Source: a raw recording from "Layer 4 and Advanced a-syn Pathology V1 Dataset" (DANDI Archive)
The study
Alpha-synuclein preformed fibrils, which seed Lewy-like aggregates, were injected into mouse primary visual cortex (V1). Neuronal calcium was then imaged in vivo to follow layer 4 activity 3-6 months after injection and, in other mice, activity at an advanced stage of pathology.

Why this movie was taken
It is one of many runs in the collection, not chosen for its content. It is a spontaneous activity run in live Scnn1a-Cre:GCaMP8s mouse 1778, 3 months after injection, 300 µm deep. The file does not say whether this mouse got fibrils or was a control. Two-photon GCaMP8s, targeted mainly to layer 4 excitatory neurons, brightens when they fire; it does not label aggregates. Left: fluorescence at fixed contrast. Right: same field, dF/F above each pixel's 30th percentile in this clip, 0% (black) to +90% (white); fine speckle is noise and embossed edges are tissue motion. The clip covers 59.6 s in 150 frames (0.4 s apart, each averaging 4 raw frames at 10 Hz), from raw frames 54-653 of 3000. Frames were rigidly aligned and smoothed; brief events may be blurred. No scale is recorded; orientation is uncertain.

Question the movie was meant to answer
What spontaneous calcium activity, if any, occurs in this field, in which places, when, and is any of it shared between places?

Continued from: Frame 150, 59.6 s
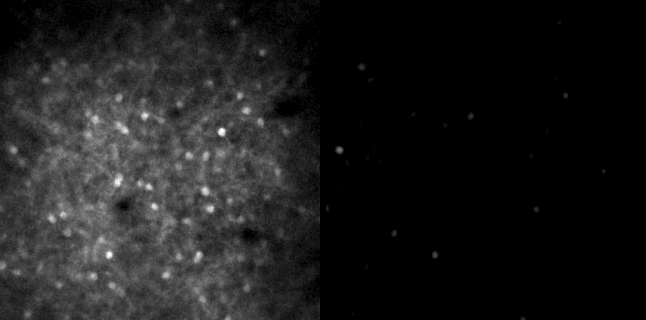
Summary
Excitatory neurons, mainly of layer 4, receive visual thalamic and local cortical input. Spikes admit calcium, which brightens GCaMP8s until the calcium is cleared. Without a stimulus, activity passed among small, changing sets of cells. The brightest starting cell stayed active for several seconds, dimmed by 8.8 s and was no longer distinct at 14.4 s, when different neurons dominated. Other neurons fired abruptly and faded within seconds, as at 8.4 and 14.4 s. Some fired in separate bouts, including one near the far-edge vessel from 20.4 s and again from 56.4 s.

A weaker signal shared by dendrites and axons rose and fell beneath this, notably at 5.6-6.0, 7.2-8.8, 17.6-22.0 and 35.6-37.6 s. The field became quieter from 22.0 to 33.2 s, although a few cells kept firing. Near the central vessel, a pair brightened together at 48.8 s and a cluster at 52.4-53.2 s. In the dips at 42.8 and 59.6 s the haze faded more than the cells and the tissue pattern stayed in place. Broad loss of neuropil activity therefore fits better than refocusing, though overall dimming may add to it.

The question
The movie answers this largely. Spontaneous activity is clear: separate cell bodies across the field light up at different times, shown by the different active sets at 0.0, 7.2, 14.4 and 35.6 s. The abrupt cells at 8.4, 14.4 and 54.8 s are the best evidence for individual firing, because each rose as the neuropil fell.

The diffuse neuropil signal is shared: its fluctuations in the four quarters of the field correlate at 0.84-0.95. Coherent neuropil is known in mouse V1 (PMC5519560), but motion and brightness changes may contribute here. Among cells, the central-vessel group at 48.8-53.2 s is the strongest candidate for local sharing (pairwise correlations 0.68-0.77 above surrounding neuropil, beyond time-shifted traces). No burst recruited most cells; at most about a fifth of detected cells were strongly active at once. Spike counts and any effect of alpha-synuclein cannot be determined.

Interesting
1. Nearby neurons sometimes peak in turn, as at 12.4 and 46.0-49.6 s, yet those pairs correlate positively over the minute, and near pairs are not clearly more opposed than distant ones. Mutual inhibition is therefore not supported; shared slow drive with separate bursts fits better, with moderate confidence. Pairwise correlations over the full 3000-frame run would test this.

2. One neuron is bright in raw fluorescence in every frame shown here, but its calcium is not fixed. It is about 50% above baseline in the first second, below baseline at 11-18 s and strongly raised at 38.4-41.2 s. High expression or raised resting calcium could explain its brightness at rest, with firing on top; display saturation hides part of this. Calcium-insensitive excitation, lifetime calibration or targeted electrical recording could separate these.

3. Some neurons stay active for many seconds, whereas others fire briefly. I am moderately confident in this difference, but saturation hides firing rates. It could reflect recurrent drive or intrinsic excitability, and possibly pathology. Simultaneous electrical recording, synaptic blockade and comparison of treated with control mice would test this.

